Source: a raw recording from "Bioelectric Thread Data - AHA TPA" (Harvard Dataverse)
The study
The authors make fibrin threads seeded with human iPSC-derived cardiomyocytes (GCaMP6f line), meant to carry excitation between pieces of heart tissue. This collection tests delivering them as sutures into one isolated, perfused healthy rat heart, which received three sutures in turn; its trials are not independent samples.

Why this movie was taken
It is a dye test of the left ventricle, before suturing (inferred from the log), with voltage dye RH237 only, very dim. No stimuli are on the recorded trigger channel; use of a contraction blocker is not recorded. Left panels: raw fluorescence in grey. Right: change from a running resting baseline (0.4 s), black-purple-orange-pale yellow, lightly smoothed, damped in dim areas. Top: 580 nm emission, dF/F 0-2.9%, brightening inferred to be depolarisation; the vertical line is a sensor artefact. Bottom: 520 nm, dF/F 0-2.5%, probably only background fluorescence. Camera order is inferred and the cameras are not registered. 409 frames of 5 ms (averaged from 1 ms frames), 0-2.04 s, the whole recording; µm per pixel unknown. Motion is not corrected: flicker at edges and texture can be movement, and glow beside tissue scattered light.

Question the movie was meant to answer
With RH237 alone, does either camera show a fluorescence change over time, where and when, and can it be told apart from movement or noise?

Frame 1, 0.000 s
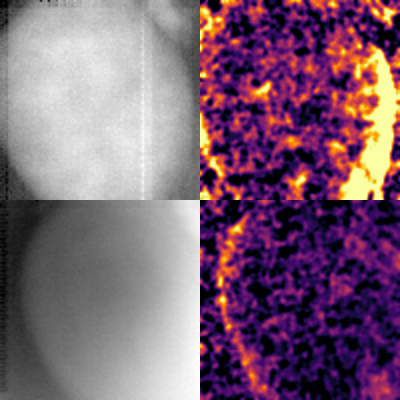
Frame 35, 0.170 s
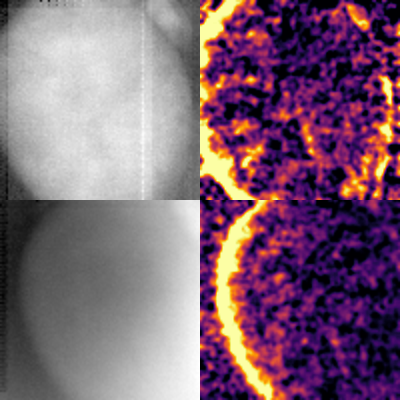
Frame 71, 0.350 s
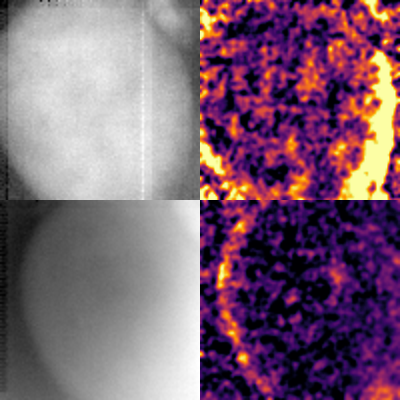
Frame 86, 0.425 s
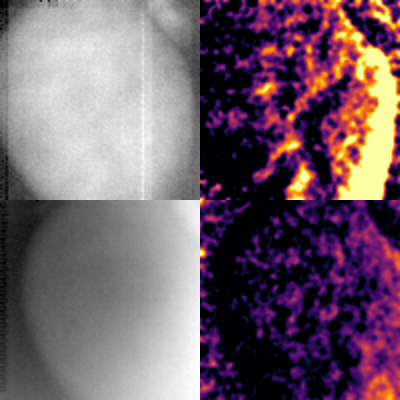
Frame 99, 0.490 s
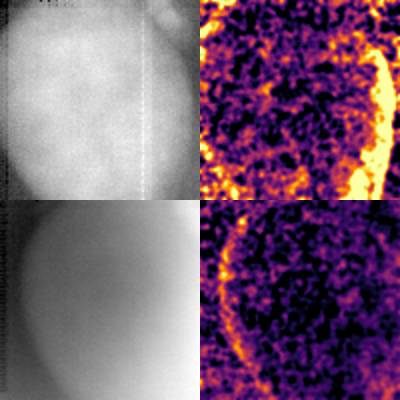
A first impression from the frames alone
The sway slows as it shrinks and then partly regrows, which suggests two superimposed rhythms rather than simple passive decay. Frames and notes: early swings take about 0.35 s. The interval between crescent-side ends near 1.10, 1.48 and 1.86 s, and between rim-side ends near 1.285 and 1.68 s, is 0.38-0.395 s. The excursion is smallest near 1.48 s and slightly larger at 1.855 s, where the crescent is broader and brighter than at 1.515 s. Part of this brightness comes from the action potential at 1.865 s, but the crescent was already continuous at 1.820 s. Established physics: a lightly damped linear oscillator keeps its period as it decays, and a simple pendulum shortens slightly. Slowing plus regrowth is not what plain damping gives. Inference: a slow free sway of about 2.9 Hz added to a weaker component at the electrical rate of about 3.6 Hz would interfere with a beat of roughly 1.4 s. It would also slow the apparent swing exactly when its amplitude is smallest. A hidden heartbeat-driven or pump-driven motion could therefore be present although no movement at the impulse rate is obvious by eye. This changes the notes' reading that the sway is only settling.

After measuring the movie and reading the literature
Hanging heart's sway needs more than damping
The isolated heart's sideways sway really does fade and then partly return, which one dying swing cannot explain; a second, slightly faster component is needed, and a steady rhythm at exactly the heart rate does not describe it well, although a small push from each heartbeat cannot be excluded.

The test that would settle the cause, with pump speed known or the heart arrested, cannot be run here. What can be settled is the movement itself.

The ventricle swings sideways and the swing fades. The first reader saw it slow as it shrank and then recover. Tracking raw outlines rather than dF/F confirms this in 2 of 2 cameras: successive excursions at 520 nm are 1.09, 1.07, 0.88, 0.57, 0.31 and 0.40 native pixels, and intervals lengthen from about 0.35 to 0.37-0.395 s. Residuals from a single decay correlate at 0.81 between cameras. It is movement, not action-potential brightness, and the running baseline cannot have made it.

One damped swing does not explain it. It leaves 0.098 px rms; a drifting frequency leaves 0.084; a decaying 2.82 Hz sway plus a weak steady rhythm leaves 0.036. Of 320 simulations of one oscillator shaken by white random kicks, none matched. The claim that more than passive decay is present is therefore supported. Fading and regrowth are also seen in 3 of 5 other movies of the same heart.

The proposed source, a rhythm at the electrical rate, is not supported as the whole answer. In 000 the extra rhythm prefers 3.46 Hz, not 3.556; in 001 about 3.24 Hz, not 3.60. In both cameras of both movies, 0 of 80 resamples with a true heart-rate rhythm gave so low a frequency. In 004 the same test is not decisive. Activity at 3.3-3.45 Hz persists in 009 and 010, where the heart fires at only 2.7-2.8 Hz.

Several measurements speak for a heartbeat contribution and lower my confidence. Kicks after each upstroke fit 000 nearly as well, with similar delay in 001. Estimated force at the heart rate has a similar phase in 6 of 6 movies. Adding a heart-rate term to two free rhythms improves 000 and 001, and then moves the supposed 3.46 Hz line, so that line is not secure. Movie 009 has its strongest line close to its heart rate and an excess at twice that rate. Long-movie frequencies wander, which suggests irregular disturbance. A second suspension mode, pump or bench motion remains inference.

The record does not mention sway and no source paper was found. The nearest opened paper, PMC7264405, hangs hearts by the aorta and corrects motion, but the passages read analyse no sway. This is chiefly a mechanical property of one preparation: a warning that its baseline sway should not be removed as one damped sinusoid. A heartbeat push is possible but not shown.

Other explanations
1. Heartbeat push as part of the motion: about 0.35. For: equal kicks at upstroke plus 0.17-0.20 s fit 000 well (0.0395 px against 0.0350) and have similar delay and sign in 001. The estimated force at the heart rate falls within 90-149 degrees in 6 of 6 movies, nominal p = 0.0005, though this assumes a resonance frequency and independent, unbiased phases. The added heart-rate term improves 000 and 001, and 009 shows 2x heart-rate motion. Against: kick trains prefer periods of 0.29, about 0.31 and 0.29 s in 000, 001 and 004 against heart periods of 0.281, 0.278 and 0.311 s; no clear 2x excess in 010 dx.

2. Heartbeat as the only second component, at constant strength: about 0.05; see the bootstrap. Kicks of unequal strength fit 001 about as well as a free rhythm (0.0433 against 0.0450) and are not excluded.

3. One oscillator with drifting stiffness: cubic phase leaves 0.084 px, adding a free cubic envelope 0.054. About 0.02.

4. One oscillator with white random kicks: 0 of 320 simulations reproduced both the poor single fit and the clean two-component fit of 000. About 0.05 as the sole cause; other kinds of disturbance were not simulated.

5. Pump: cannot be tested, since its speed is not recorded and whether it was off in 010 is unknown. Included in the best explanation.

6. Tracking or display artefact: rejected, both cameras agree.

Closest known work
Nearest opened: PMC7264405 (opened at search words), rabbit hearts held only by the aorta at the perfusion outflow. Same: a suspended heart free to move, with motion corrected. Differs: no sway analysis in the passages returned.
PMC10952556 (opened at search words): review of contraction-related motion in optical mapping; no swing or pump motion in the passages returned.
PMC6224482 (opened at search words): sub-pixel tracking, with artefacts at 0.4 px motion. Same: method and size; differs: contraction, not sway.
PMC6004416 (not opened; abstract): cardiomyocytes on fibrin microthreads.
What is left as new: only the measured non-monotonic sway of this one preparation. None of these was read in full.

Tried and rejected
- My first conclusion, that a fixed second line stays at 3.3-3.5 Hz in every movie, was narrowed: it shifts when a heart-rate term is added and wanders in the long movies.
- Twice the heart rate in 000: 0.005 px with two-component fitting. A cruder base with masked samples gave 0.06 px; I do not rely on it, because fixed-frequency bases and beat-locked gaps can inflate it. The whole-tissue 580 nm region gave 0.025 px unmasked, where the action potential itself may leak in.
- Chirped main sway plus heart rate: 0.0401 px against 0.0347 with a free second frequency.
- Beat-averaged force over seven beats: inconclusive, because sway leaks in.
- The unaveraged 1 ms frames were not available.

